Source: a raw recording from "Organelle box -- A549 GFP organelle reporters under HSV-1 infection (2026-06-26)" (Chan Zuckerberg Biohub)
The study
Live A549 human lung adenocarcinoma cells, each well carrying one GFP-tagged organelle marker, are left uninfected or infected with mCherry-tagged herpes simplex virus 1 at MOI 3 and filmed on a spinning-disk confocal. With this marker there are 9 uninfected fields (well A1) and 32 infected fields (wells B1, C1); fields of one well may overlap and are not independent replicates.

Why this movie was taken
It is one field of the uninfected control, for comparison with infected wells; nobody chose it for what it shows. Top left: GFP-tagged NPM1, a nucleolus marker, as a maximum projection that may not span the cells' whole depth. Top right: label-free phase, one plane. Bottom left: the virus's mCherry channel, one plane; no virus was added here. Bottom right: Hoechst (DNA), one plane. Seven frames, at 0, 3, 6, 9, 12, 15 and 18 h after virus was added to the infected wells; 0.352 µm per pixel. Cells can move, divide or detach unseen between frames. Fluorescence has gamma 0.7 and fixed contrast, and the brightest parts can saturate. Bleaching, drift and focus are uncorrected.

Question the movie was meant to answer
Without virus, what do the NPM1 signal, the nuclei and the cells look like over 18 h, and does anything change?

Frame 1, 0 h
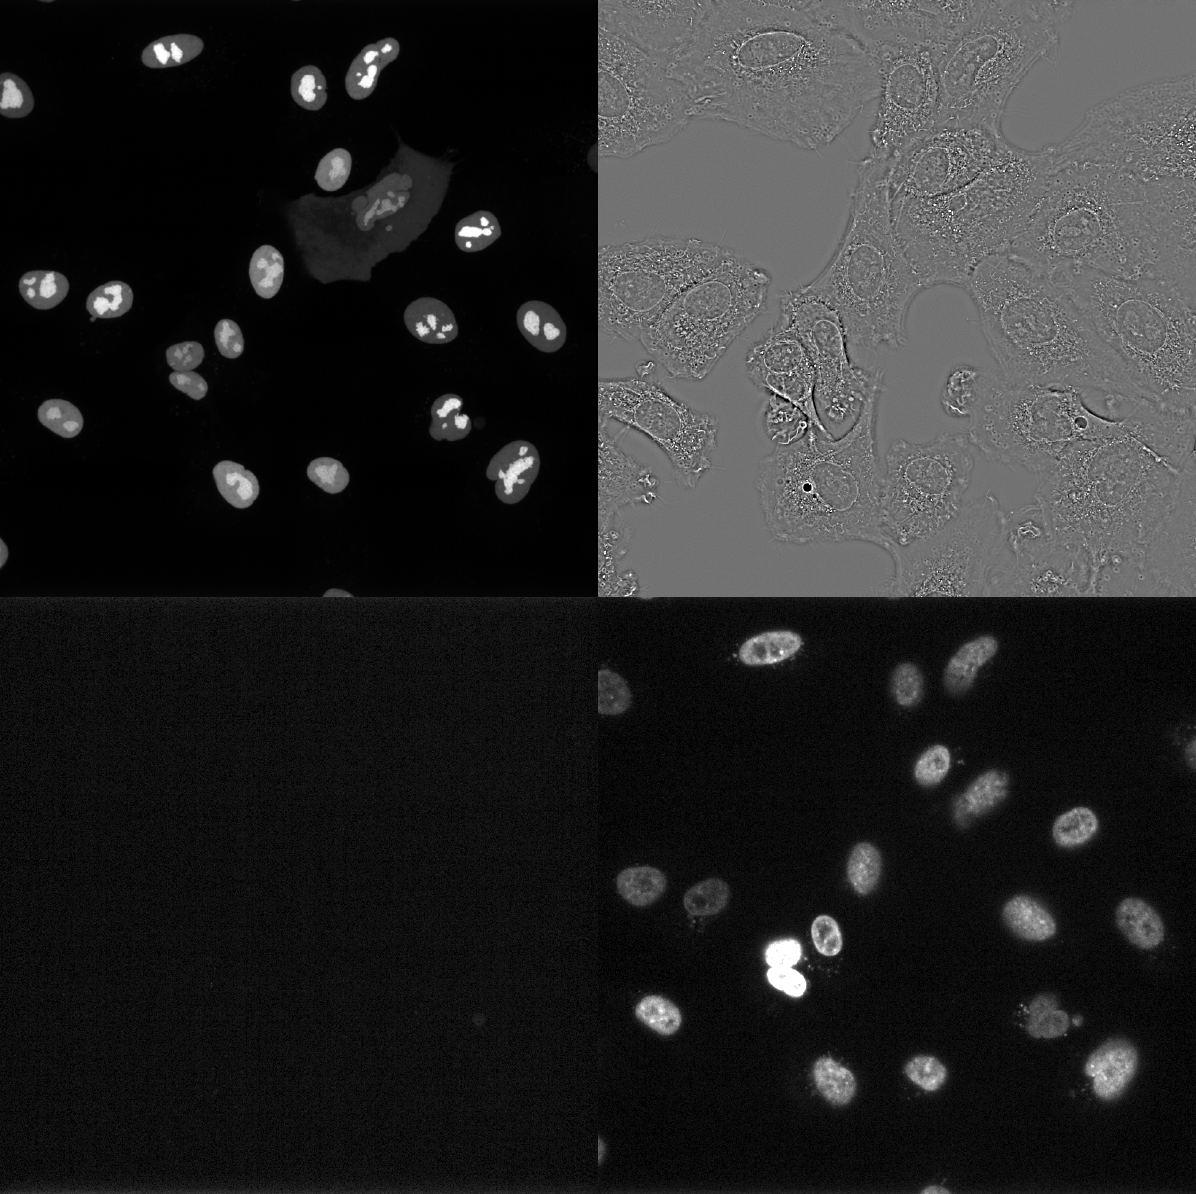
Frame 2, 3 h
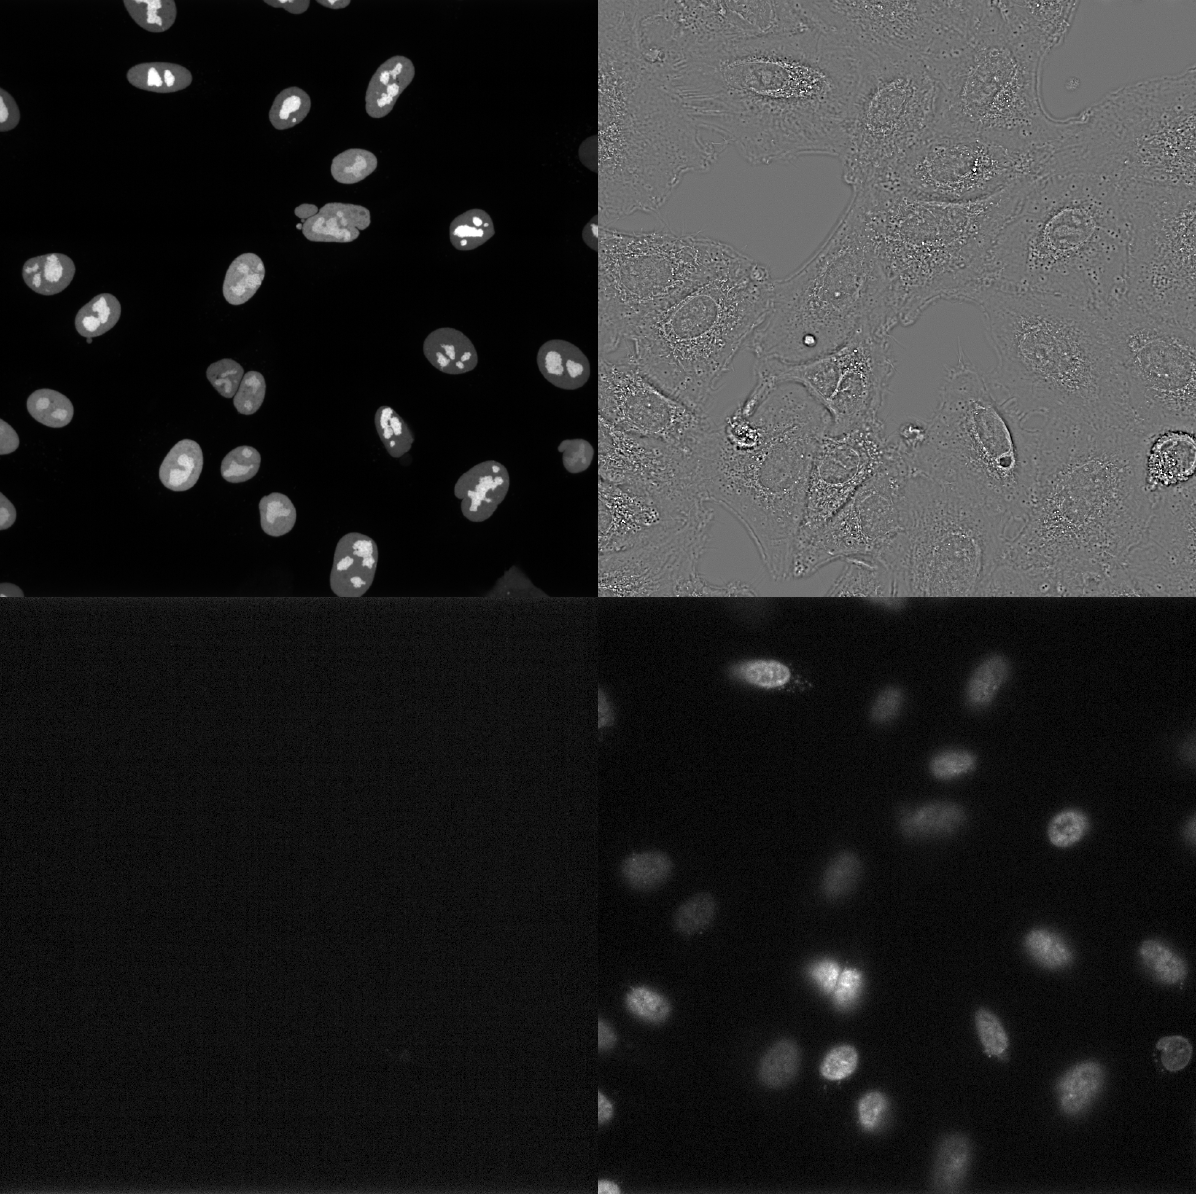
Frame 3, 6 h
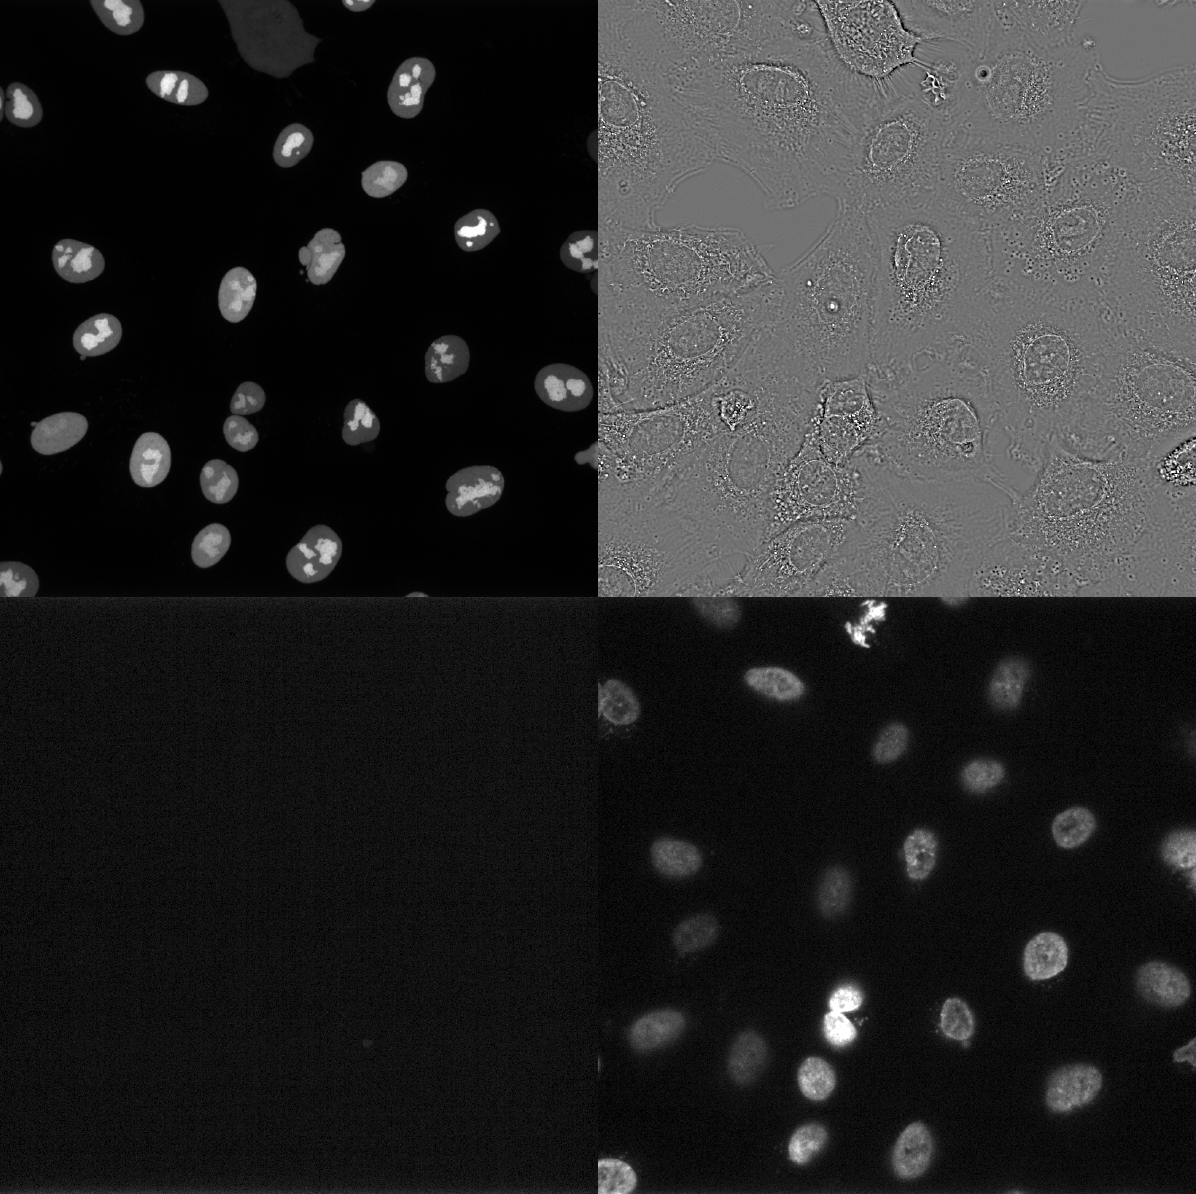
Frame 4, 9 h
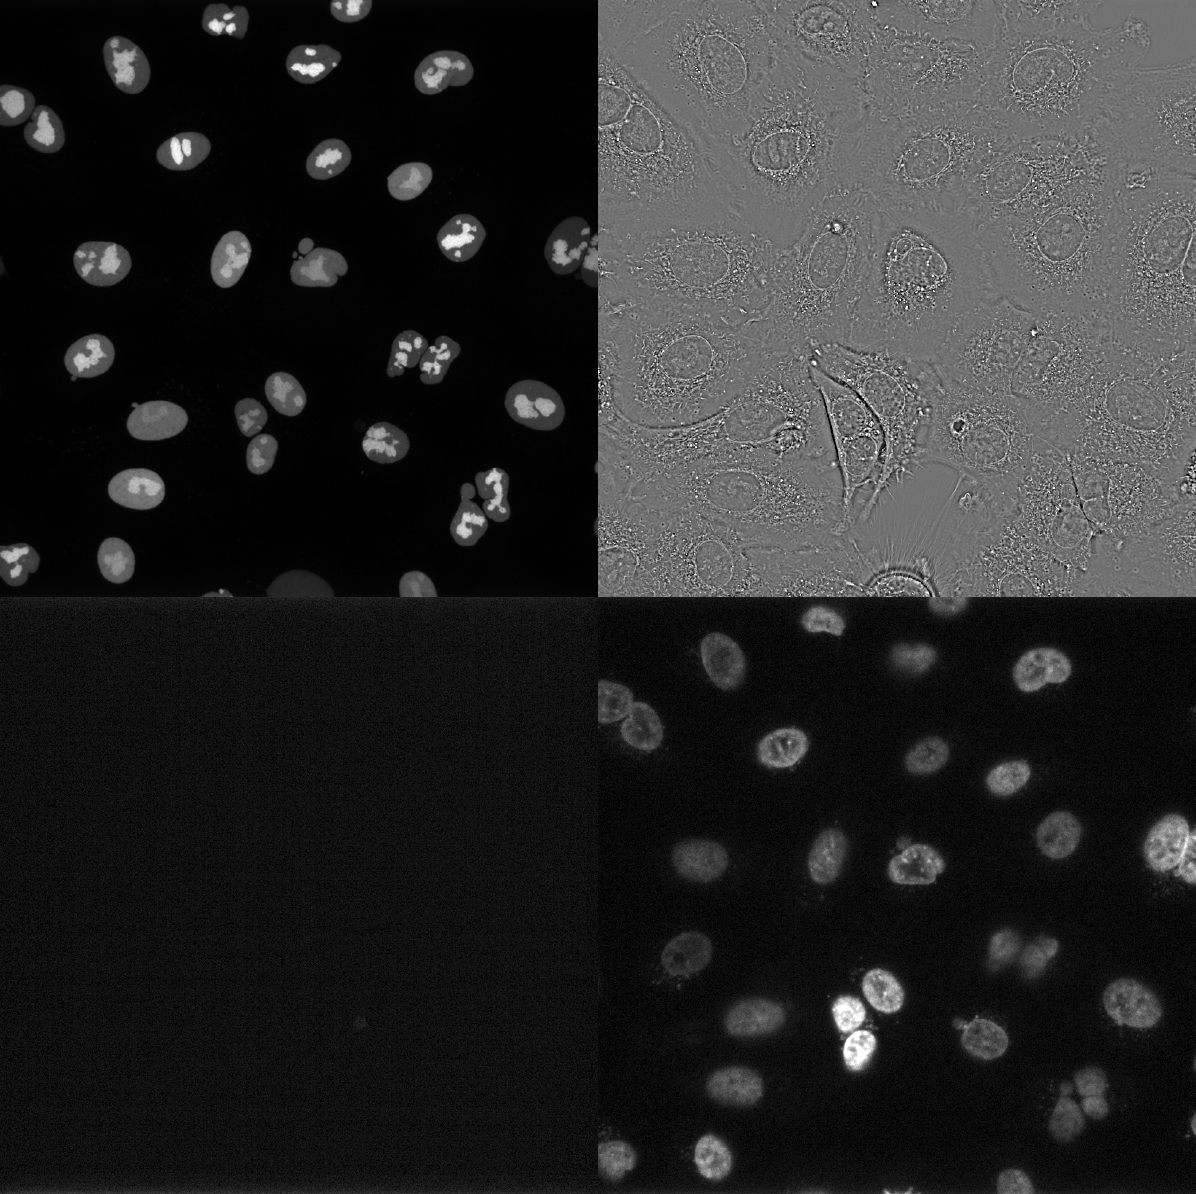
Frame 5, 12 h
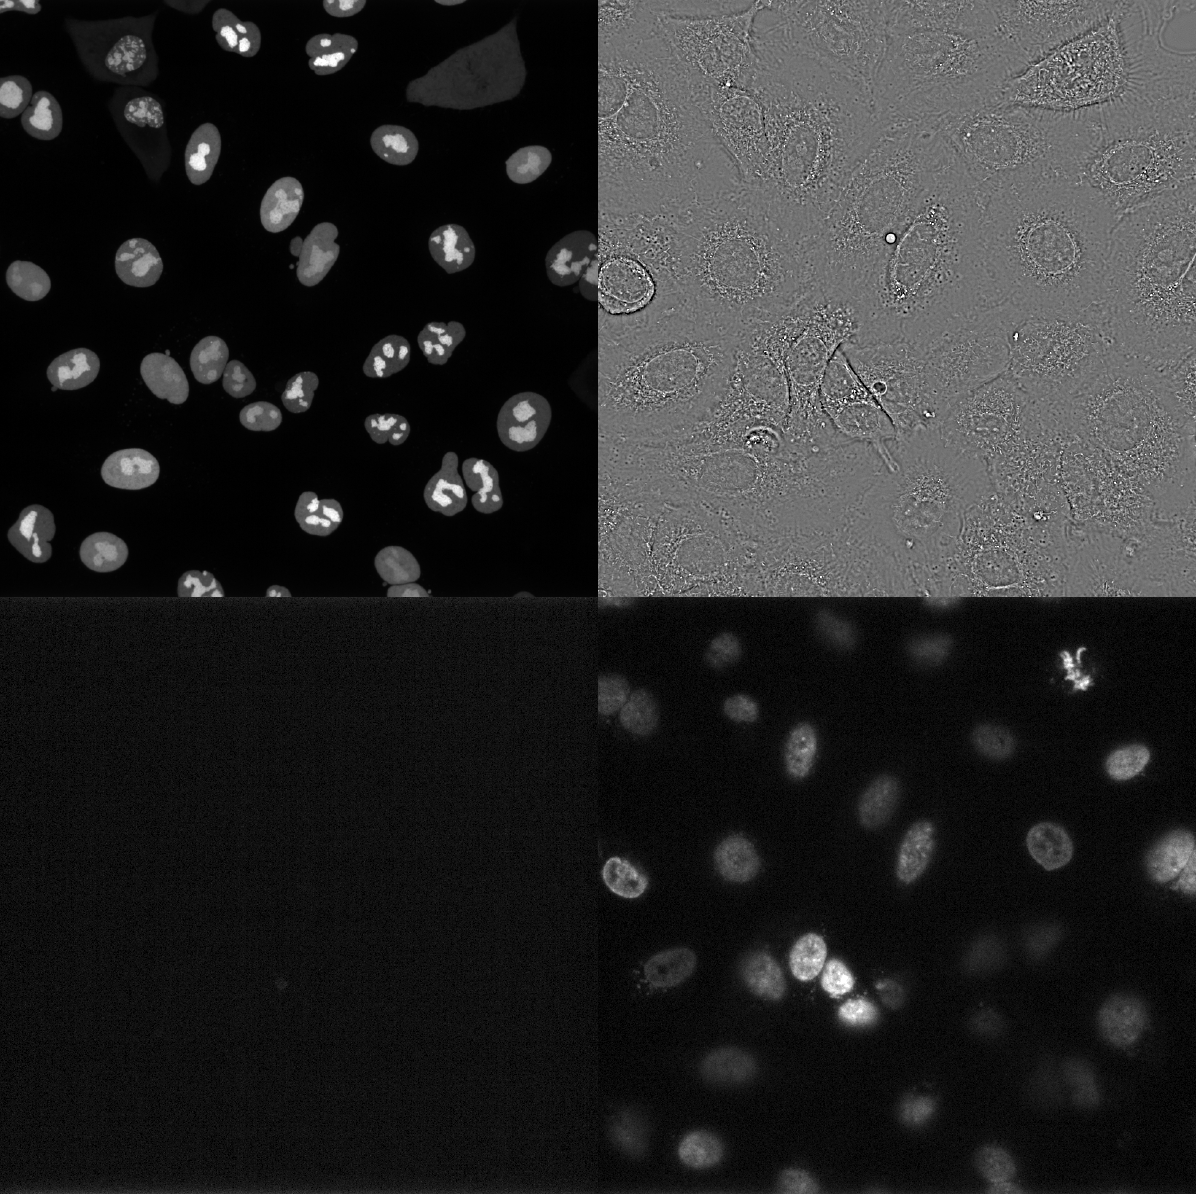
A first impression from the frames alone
Cells with high nucleolar NPM1 contrast appear to divide more often than low-contrast cells. The notes establish two NPM1 partition groups but do not relate them to division. When I retrace nuclei by eye, about six that started with high contrast are each probably replaced by a pair by 18 h: two right-half cells by 9 h, the debris-bearing cell by 12 h, one upper-left cell by 15 h, and a left and a right cell by 18 h. In contrast, two large low-contrast nuclei, the faint-nucleolus cell, the misshapen nucleus and the abutting pair show no division. At least two low-contrast cells did divide (the left-edge cell and the Hoechst-bright neighbour), so this is a bias and not a rule. Strong NPM1 retention in nucleoli is expected where rRNA synthesis is active, so the low group may be slow-cycling or less biosynthetic. A subclone or a tag effect is also possible. The numbers are small, tracks have 3 h gaps, and the cells are not independent.

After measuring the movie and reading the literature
No reliable link between NPM1 contrast and division
Cells with brightly contrasting nucleoli divided more often in this one field (7 of 11 against 1 of 9), but in three other fields of the same well the counts were 18 of 39 against 13 of 30, so a link is not established, although a modest one cannot be ruled out.

What failed comes first: the division bias was not confirmed where it could be tested independently, and its proposed cause could not be tested at all. In three uninfected fields not used to form the idea, 18 of 39 high-contrast and 13 of 30 low-contrast founders divided (field-stratified OR 1.54, p=0.44). Blinded fate calls, a second well, and cell-cycle or rRNA-synthesis markers were not available.

Nucleophosmin (NPM1) gathers in nucleoli. In these uninfected A549 cells the tagged protein does so to two degrees: nucleolar/nucleoplasmic ratios cluster near 1.8 and at 3-5, with few between. This split appears in all four uninfected fields opened, and as a less clean spread at 0 h in one field from each infected well. Saturation would shrink it, not create it; the effect of the maximum projection could not be checked.

In the main movie the reader's count is essentially right: 7 of 11 high and 1 of 9 low founders divided (p=0.028). The other fields gave 5/9 versus 6/12, 9/13 versus 5/14, and 4/17 versus 2/4. They had about 89% power, by a crude test, to show a difference as large as 46% versus 11%, though far less for a modest one.

Several measurements lean the other way. All four fields together give 25/50 versus 14/39 (OR 2.29, p=0.074). Leaving out A1_5 gives p=0.017, and leaving out A1_3 p=0.041. Doubtful fates settled for high give p=0.042. High-class counts rose by a larger factor in every field, although entry at the edges confounds that. Thus equal rates are not shown either.

Cycle stage is an ordinary contributor. Low nuclei were smaller at 0 h, and founders that divided were larger in both classes. With area and field in the model the class OR is 2.01 (0.68-7.83) overall and 1.18 (0.29-5.52) in the other three fields.

The slow-cycling, less biosynthetic reading is therefore not supported: 14 of 39 low founders divided within 18 h, and no relevant marker was imaged. I noticed no daughter of the opposite class among the 39 divisions, which fits tagged-allele or clonal differences, but contrast was visible during linking and no genotype exists.

The record has no paper. The nearest source opened, a review, ties NPM1 to ribosome production and proliferation but compares no such classes. These conclusions cover 89 founders in four fields of one well.

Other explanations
1. A real, modest division difference between the classes (about 30%). For: OR 2.29 over four fields; two leave-one-field-out subsets at p=0.017 and 0.041. Against: held-out 18/39 versus 13/30; stratified p=0.44; adjusted OR 1.18 (0.29-5.52).

2. Low contrast means slow-cycling, less biosynthetic cells (the reader's cause; about 5%, included in rival 1). For: NPM1 and nucleolar activity are linked with proliferation in the literature. Against: 14/39 low founders divided in 18 h. Untested: no rRNA-synthesis, Ki-67, p27 or EdU signal.

3. Cycle stage at 0 h, such as recent birth, accounts for most of it (about 10%). For: low nuclei are smaller (median 1398 versus 1831 px) and founders that divided were larger in both classes (1865 versus 1633 px; 1454 versus 1337 px); new sister pairs are present. Against: adjusting for area lowers the all-field OR only from 2.29 to 2.01.

Origin of the classes (separate; tag, allele or clone about 60%, untested). For: low nuclei have more nucleoplasmic but less total signal at 0 h (0.259 versus 0.186; 388 versus 569, n=33 and 42), and I noticed no daughter of the other class in the 39 divisions scored. Against: parent-daughter links were made with contrast visible and the automatic tracker used the ratio, so that inheritance is partly circular; some daughters were not identified or left the field.

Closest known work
Nearest opened: PMC11312075 (keyword passages), a review: NPM1 acts in ribosome biogenesis and proliferation, blocking it reduces proliferation, and the isoform without the C-terminal nucleolar signal is mainly nucleoplasmic. Same: NPM1 location and proliferation are linked in principle. Differs: no single-cell division rates by contrast class. What would be new is only such a difference within an untreated tagged line, and that is not established here.

PMC11347172 (passages): live nucleolar-nucleoplasmic shuttling in HeLa PARP1-eGFP + NPM1-mCherry cells. Similar measurement; differs in aim (PARP1 under stress); the passages read report no division comparison.

PMC11037917 (passages): split-mNeonGreen tagging; random lentiviral integration of the large fragment gives heterogeneous expression. Relevant to tagged pools only.

PMC5133708 (not opened; abstract): stress releases NPM1 to the nucleoplasm; not untreated classes.

PMC2033703 (not opened; title only): proliferative rapidity in leukaemic blasts; a related idea.

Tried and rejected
Automatic nearest-neighbour linking: used for labels only, because it mis-linked neighbours of different class (main #15; A1_3 #44; A1_4 #53/#60).

Class switching: 9 of 88 tracks with at least four points cross 2.25. By eye these are mis-links, dim or borderline cells, or brief changes around mitosis (A1_3 #6: 3.4, 2.1, 4.9; A1_4 #29: 2.8, 2.2, 3.1; A1_5 #17). So the ratio does move around mitosis; I saw no convincing lasting switch, but linking used the ratio, so this test is weak.

Class counts over time (main high 12 to 35, low 7 to 14; high rose by a larger factor than low in all four fields): in the direction of the claim, but not used as rates because cells enter at the edges and mitotic cells and debris are miscounted.

Field overlap: strip matching at most 0.87 versus 1.0 for a same-frame control; no clear sharing, rough test.

Display: high nucleoli saturate in places (median 0.6% of pixels per nucleus, at most 22%; low none). Clipping lowers high ratios and cannot create the split. The unknown black point makes ratios relative. The maximum projection adds out-of-nucleolus signal and may shift ratios with nuclear thickness; the stacks are unavailable, so this is untested. It could affect class assignment, not the division counts themselves.

Sampling: 3 h gaps, edge losses and nuclei overlapping in projection could hide or mimic divisions.

